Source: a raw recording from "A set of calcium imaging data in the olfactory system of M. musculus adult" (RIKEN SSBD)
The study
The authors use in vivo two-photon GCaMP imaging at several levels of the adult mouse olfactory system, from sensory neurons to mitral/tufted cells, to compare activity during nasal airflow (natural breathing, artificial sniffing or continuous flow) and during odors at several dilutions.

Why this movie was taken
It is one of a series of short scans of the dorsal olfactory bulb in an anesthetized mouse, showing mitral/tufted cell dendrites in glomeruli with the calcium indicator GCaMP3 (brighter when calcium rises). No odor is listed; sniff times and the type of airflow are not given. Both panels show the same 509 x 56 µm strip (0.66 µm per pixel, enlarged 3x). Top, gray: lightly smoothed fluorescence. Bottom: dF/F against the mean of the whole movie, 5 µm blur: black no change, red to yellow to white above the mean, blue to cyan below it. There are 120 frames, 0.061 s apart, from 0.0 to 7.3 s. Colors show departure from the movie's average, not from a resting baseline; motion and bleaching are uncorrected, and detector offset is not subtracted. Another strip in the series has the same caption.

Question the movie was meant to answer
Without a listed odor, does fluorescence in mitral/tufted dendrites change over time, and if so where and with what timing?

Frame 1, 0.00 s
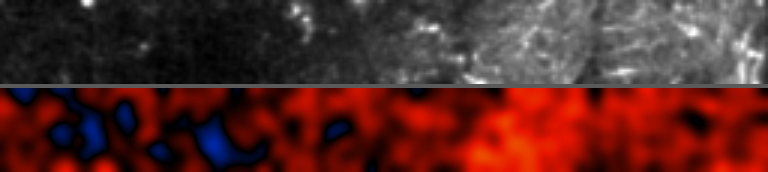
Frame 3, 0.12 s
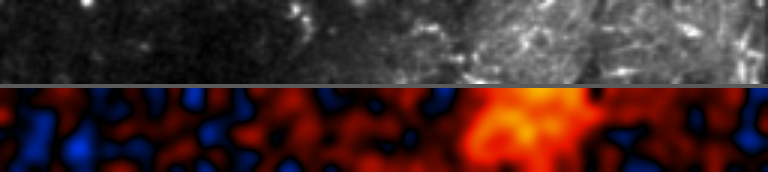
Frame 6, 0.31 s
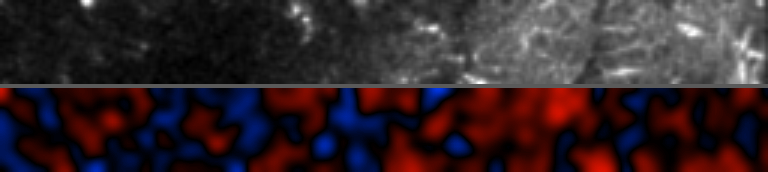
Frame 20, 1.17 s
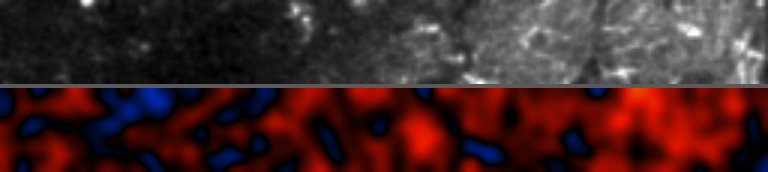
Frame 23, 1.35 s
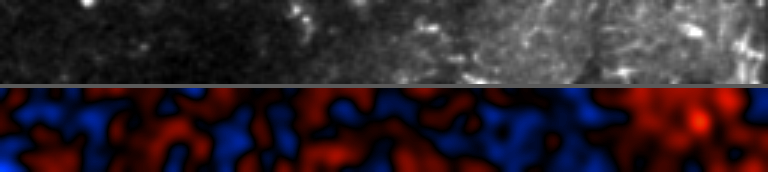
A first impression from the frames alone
One glomerulus pulses near 2.8 Hz without a listed odor while its equally labelled neighbour does not. GCaMP3 in the first tuft rises about every 0.35 s. Single rises fill the territory and stop at the dark gap (clearest at 0.12, 0.80, 3.68 and 6.44 s). The neighbour joins only a few of them. A focus or brightness change should affect both densely labelled territories. Established: anesthetized rodents breathe at 2-4 Hz, and sensory neurons can respond to airflow. Inference: breath-paced or artificially paced airflow drives this glomerulus selectively. Intrinsic bursting at the same pace is not excluded.

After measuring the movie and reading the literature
Breathing-rate pulsing differs between two neighbouring glomeruli
In one 7-second recording without a listed odor, one tuft of smell-relay dendrites in an anesthetized mouse pulses about 2.8 times a second, at least twice as strongly as its equally bright neighbour; the rate fits breathing, which was not recorded, and such breathing-locked activity is already known.

What cannot be tested comes first. The record has no breathing, airflow or second-color trace, so the cause of the rhythm is inferred. A control run at the end also went against me: the pulsing tuft follows its own movie's tissue motion no better than that of a separate recording (|r| 0.80 for both). Cycle-by-cycle locking to motion is not shown.

What is seen: in one anesthetized mouse recording, one tuft pulses at 2.83 Hz by 3.1% (95% CI 2.3-3.9), above 2,000 of 2,000 red-noise surrogates. Its phase shifts down the strip by 64 degrees, as the raster predicts for a true 2.8 Hz signal, although one of three tufts checked, in movie 41, did not fit. The equally bright neighbour has 0.6% (CI 0.1-1.3) and no significant peak; a 1.5% rhythm would have been found in 94.5% of trials. The ratio is at least about two. Rises above 3% came in 15 of 20 cycles in the tuft and 4 of 20 in the neighbour; red noise gives 7-14, so the spectrum is the real evidence.

The first reader's contrast holds for this pair. But the tuft is not alone: 6 of 11 labelled territories in two movies pass the surrogate test, 2 of 4 here and 4 of 7 in movie 41. Coupling looks graded. The neighbour is not silent; it has slower events.

Why breathing: the rate fits 2-4 Hz, recurs in a second field (2.84 Hz), and a sideways image motion of about 0.05 um near 2.8 Hz appears in 7 of 8 tested, partly overlapping regions. Moving the mean image by that amount changes the tuft by 0.02%, so lateral motion is not the source. Focus motion is less well excluded: sharpness varies at 2.83 Hz in 6 of 11 territories, including the neighbour, whose brightness nevertheless hardly changes. I give breath- or sniff-rate dendritic activity about 75%, focus motion about 10%.

Untested: nasal airflow, ambient odor, central drive or entrained bursting. In rat, breath-locked firing survived olfactory-nerve block (PMC3166066).

This is known. PMC7378796 reports odor-free sniff locking in most glomeruli and tufted cells and fewer mitral cells. PMC13116878 says the probable source paper found airflow-responsive mitral dendrites in 80% of glomeruli, so strong and weak neighbours are expected. I could not read that paper. What is left is one more example, from one pair.

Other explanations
Axial or focus motion: about 10%. For: sharpness varies at 2.83 Hz in 6 of 11 territories (p<0.05), including weakly pulsing B (p=0.010) and g4 (p=0.043); in pulsing tufts this may just reflect diffuse brightening. Against: B's sharpness changes but its brightness barely does, and A and B are equally bright, with a step at the gap.
Lateral motion: <1%. The mean image moved by the measured shift gives 0.016% in A; ten times that, 0.18%.
Intrinsic bursting unrelated to breathing: about 7%. Same rate in two fields and in tissue motion argues against it.
Scanner or acquisition rhythm: about 3%. For: motion in the two files has similar phase at the start and correlates at zero lag (0.74 in 2.4-3.3 Hz). Against: mean motion frequency differs slightly between movies (-11.5 vs +8.3 degrees/s from 2.83 Hz), and A (-5.1) and g1-m3 (+3.6 to +9.3) differ in the same direction.
Hemodynamic signal: about 4%; no second channel.
Laser or detector: <1%; B bounds a common gain change.
Red noise: <1%, from the spectra and the repeat.

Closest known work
Nearest: PMC7378796, opened. Two-photon GCaMP6f, anesthetized and awake mice, without odor. Same: sniff-locked calcium activity at 2-4 Hz, in 90.2% of sensory-terminal glomeruli, 67.5% of tufted and 17.8% of mitral cells under anesthesia, with varied phase. Differs: it measured sniffs; it imaged sensory terminals and M/T somata, not M/T tufts with GCaMP3. Left as new: only this one adjacent strong/weak pair of tufts, which is an example, not a new kind of result.
PMC13116878, opened: glomerulus-specific basal activity partly driven by airflow; summarises Iwata 2017. Differs: slow ratiometric imaging.
PMC6597857, opened: clean-air inhalation at 0.25 Hz excited 9.5% of superficial tufted and 0 of 89 mitral cells; selective, but somata and slow artificial inhalation.
PMC3166066, opened: 67% of monitored rat bulb units were breath-synchronised and stayed so under olfactory-nerve lidocaine.
PMC8007577, opened: respiration-locked bulb field potentials.

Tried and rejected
Withdrawn: my earlier claims that fluorescence tracks the image motion (|r| 0.8-0.9) and that drifts in phase agree. The cross-recording control shows the correlation is what two signals of one frequency give; the permuted-frame null of a check was too easy. Only the direction of mean frequency difference survives.
Regressing A on whole-image shift plus the dark area removed the peak (1.4%, p=0.77); shift from B's side alone left 1.9%, dark alone 2.2%, B alone 2.8%. I do not take this as a motion artefact, because same-frequency regressors absorb signal and the simulated motion effect is about 0.02%, but it does not exclude axial motion.
The shift estimator is imprecise: 0.1 px injected at 3.9 Hz, on top of an existing component, came back as 0.136 and 0.045 px. In movie 41 the strongest line-test frequency of motion was 3.94 Hz, not 2.8 (largest amplitude was 2.86). The 3.9 Hz component is unexplained and uncorrelated between movies.
Row phase fit prediction in A (64) and roughly g2 (54) but not g1 (4; 63 expected); row-wise motion phase was ordered in movie 50 only.
Could processing create it? The decoded movie is smoothed, 8-bit and shown at 16.3 Hz, while the record says about 28 Hz for most strips, so frames may have been averaged or resampled; the raw stack was not available. Smoothing or the whole-movie mean cannot create a 2.8 Hz rhythm in A but not B: I measured the gray panel, where no mean is subtracted. Blur can spread A into the gap and B's edge, so part of B's 0.6% may be spill. A single optical plane cannot exclude focus motion. 7.3 s holds only about 20 cycles.

